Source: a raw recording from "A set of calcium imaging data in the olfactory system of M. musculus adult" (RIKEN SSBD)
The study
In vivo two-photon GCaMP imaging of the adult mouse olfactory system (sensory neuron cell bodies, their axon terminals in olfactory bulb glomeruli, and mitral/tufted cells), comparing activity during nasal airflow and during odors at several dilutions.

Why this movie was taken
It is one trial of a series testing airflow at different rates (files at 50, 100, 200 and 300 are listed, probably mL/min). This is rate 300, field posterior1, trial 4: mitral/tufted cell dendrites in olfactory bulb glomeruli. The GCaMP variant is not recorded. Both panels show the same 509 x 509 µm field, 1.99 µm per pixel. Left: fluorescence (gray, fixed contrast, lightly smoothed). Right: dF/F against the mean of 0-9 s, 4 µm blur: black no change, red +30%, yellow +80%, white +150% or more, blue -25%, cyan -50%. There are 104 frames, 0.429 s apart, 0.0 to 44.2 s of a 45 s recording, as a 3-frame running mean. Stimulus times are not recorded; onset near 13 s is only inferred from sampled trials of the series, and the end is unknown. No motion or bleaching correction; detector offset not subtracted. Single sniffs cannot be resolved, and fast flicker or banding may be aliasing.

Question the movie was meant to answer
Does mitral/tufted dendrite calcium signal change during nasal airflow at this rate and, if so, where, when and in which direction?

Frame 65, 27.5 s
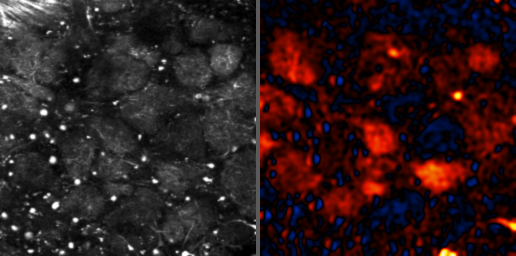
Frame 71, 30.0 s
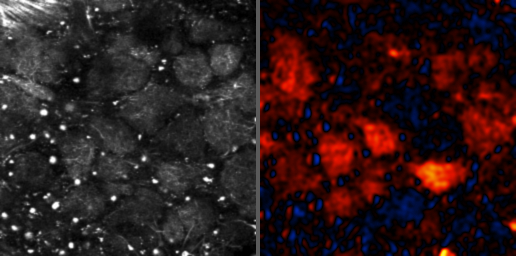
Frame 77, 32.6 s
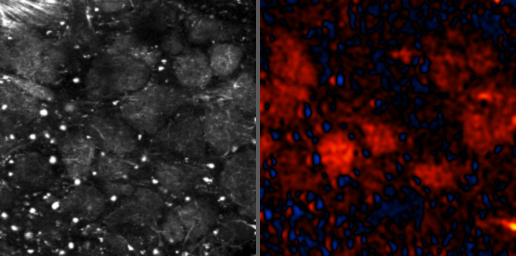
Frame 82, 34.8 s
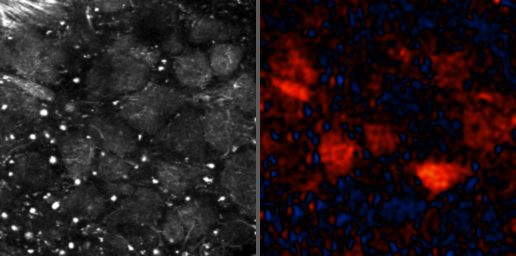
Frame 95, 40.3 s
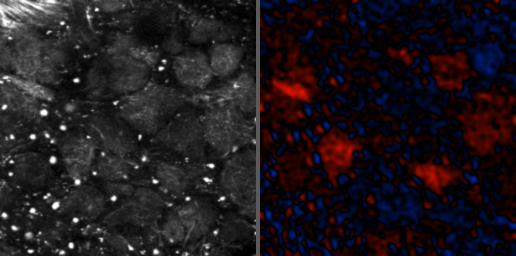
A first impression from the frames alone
After airflow the tuft map becomes a partial negative image of the response. Frames: from about 26 s the formerly suppressed or weakly driven units go above their 0-9 s mean and stay there for up to 10-15 s. The central pair and lower-central tuft sit a few percent below baseline with glomerular borders. The sharp border between the right-of-centre glomerulus and the lower-right member of the central pair is kept but its sign is reversed (28.8-34.8 s). The elongated glomerulus and its lower neighbours are exceptions, since they stay positive. Known: post-stimulus rebound and lateral inhibition exist in the bulb. Inference: this may be a bulb-wide after-effect of relative gain, through fatigue or lingering feedback inhibition in driven units and disinhibition in the others, rather than unrelated local activity. The overshoot in the unit beside the elongated glomerulus peaks near 32.6 s, late for simple rebound.

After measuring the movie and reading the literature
Some quiet smell-map units brighten when airflow stops
When a roughly ten-second stream of air through a mouse's nose ends, several units of the smell map that had been quiet or suppressed rise above their resting level for 10-20 seconds, in nearly the same pattern on each of four strong-airflow trials, but the strongly driven units mostly do not dip below rest, so this is not a true inverse of the airflow response.

First, what speaks against the title. A negative image needs driven areas to go below rest. In response-blind tiles only 6 of 86 driven ones do so in all four trials at 200-300, and 20 of 86 stay above. The two largest after-signals in the main trial are in driven glomeruli, and one, at lower right, is not among the exceptions the reader clearly named. The central pair's dip is no larger than the common offset at 50; only the lower-central tuft clearly undershoots.

The after-signal itself is real. The unit beside the elongated glomerulus goes from -24% during flow to +29% at 27-36 s, the upper-left unit from about zero to +25%. Undriven tiles are raised in 29 of 51 cases and suppressed ones in 15 of 16, against none of 216 in a pre-stimulus window. The unit map repeats at 0.93-0.97 in all three other strong trials, weakens at 100 and nearly vanishes at 50; those low rates are single trials. Drift is as large in the 50 movie and bright puncta stay within 2%. Subtracting up to 30% of neighbour light leaves the prompt and delayed after-signals.

Response and after-signal are negatively rank-correlated, -0.20 to -0.35 in five trials and zero at 50, beating a spatial-shift null in the five. This is 4-12% of rank variance, comes from the undriven side, and is absent within driven tiles. The border contrast repeats, but changes from driven/flat to flat/raised.

Timing separates the named units. Upper-left and left-margin rise within about a second of flow end in 4/4 strong trials; right-of-centre, beside-elongated and inner upper-right rise about three to four seconds later in 4/4, with one right-of-centre trial sensitive to neighbour light. The late peak at 32.6 s is the top of a plateau.

Cause is untested. Beside-elongated fits release from suppression: dip and overshoot both grow with rate. Upper-left does not, since it overshoots with no visible dip and few lit neighbours to hide one. Suppression depth did not predict overshoot across undriven units, a weak null because neighbour light masks depth. I prefer a mixture of unit-specific after-effects over one gain inversion. Sensory input, breathing or bulb circuit cannot be told apart here.

The nearest paper opened shows OFF and rebound responses to odor in juxtaglomerular neurons (PMC3578271); sniff changes can mimic offset responses (PMC3610170). What is left as new is the stereotyped M/T after-map of odorless airflow in one field. The likely source paper was not readable. Sensory-axon imaging with breathing recorded would decide between input and circuit.

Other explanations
1. Bulb-wide inversion of relative gain (first reader: fatigue plus disinhibition). For: rank correlation beats a shift null in 5/6 trials; 15/16 suppressed tiles overshoot. Against: 4-12% of rank variance, no relation within driven tiles (-0.11), 6/86 driven tiles negative against 20/86 positive, largest after-signals in driven units. About 0.12.
2. Sensory-input after-effect (breathing, mucosal drying/cooling, OSN OFF response at flow end). For: prompt OFF in units silent during flow; slow time course. Untested: no breathing trace, no OSN movie of this field. About 0.4 as the dominant source, compatible with the best explanation.
3. Post-inhibitory rebound / disinhibition in suppressed units. For: beside-elongated, suppressed tiles. Against: OFF units without dip; 3-4 s delay. About 0.35 for the delayed class only.
4. Drift, focus, bleaching. Lateral drift 0.3-0.5 px in all movies, including 50; puncta within 2% at 27-36 s. Rejected for the after-signal, about 0.03; can account for few-percent negatives.
5. Neighbour (out-of-focus) light. Subtracting up to 30% of a surrounding ring leaves after-signals of prompt and delayed units at 0.11-0.26 and keeps the delay, except right-of-centre in 200_2, which moves from 27.0 to 24.9 s; the lower neighbour of elongated drops to 0.03-0.11. It does affect suppression depths.
6. dF/F arithmetic. Split baselines leave rho unchanged. Rejected.
7. Spontaneous local activity. Rejected by the 0.93-0.97 repeat and offset locking.

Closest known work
Nearest opened: PMC3578271 (passages read): juxtaglomerular neurons, in vivo two-photon; OFF responses locked to odor offset and 4/7 odor-inhibited cells with rebound above pre-stimulus level. Same: OFF and rebound classes at the glomerular layer. Differs: odor, interneurons; no map of M/T tufts or airflow rates. Left as new: the stereotyped M/T glomerular map after odorless airflow and its timing classes.
PMC13116878 (passages read): glomerular basal map depends on nasal airflow; cites Iwata 2017 for airflow responses in ~50% of OSN and 80% of mitral glomeruli. No after-effect in passages read.
PMC8059884 (passages read): M/T suppression mostly mirrors reduced glutamate input; some glutamate responses decay slowly after odor. Bears on rival 2.
PMC3610170 (passages read): odor offset can give apparent M/T responses through sniff bursts in awake mice.
PMC11908152 (passages read): stronger excitation goes with stronger suppression during odor.
PMC8127944 (passages read): cites rebound excitation in tufted cells.
PMC3027679 (one passage read): nasal flow reshapes bulbar odor response; 5 s post-stimulus recorded.
PMC4219419, PMC4585128 (opened, no matching passages); PMC5890244 (opened, only an unrelated match on inhalation offset).
Patterson et al. 2013, odor afterimage: recalled lead; searched by title, not returned, not read.

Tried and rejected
Drift (0.3-0.5 px in all movies, including 50). Bleaching or focus via puncta (within 2% at 27-36 s). Shared-baseline bias. Spatial autocorrelation (shift null). Segmentation circularity (watershed used the after-map; blind tiles give the same sign). Neighbour light (ring subtraction to 30%). The 3-frame running mean plus my 3-frame smoothing spread about 1-2 s at most, less than the 3-4 s class difference, but too coarse to order the prompt units. Suppression depth as predictor in undriven units and ROIs: null. Exponential fits unstable, not used. SLIC crashed, replaced by watershed.
Not run because no data: no-airflow trials, flow-duration series, breathing, OSN axons of this field, second animal.

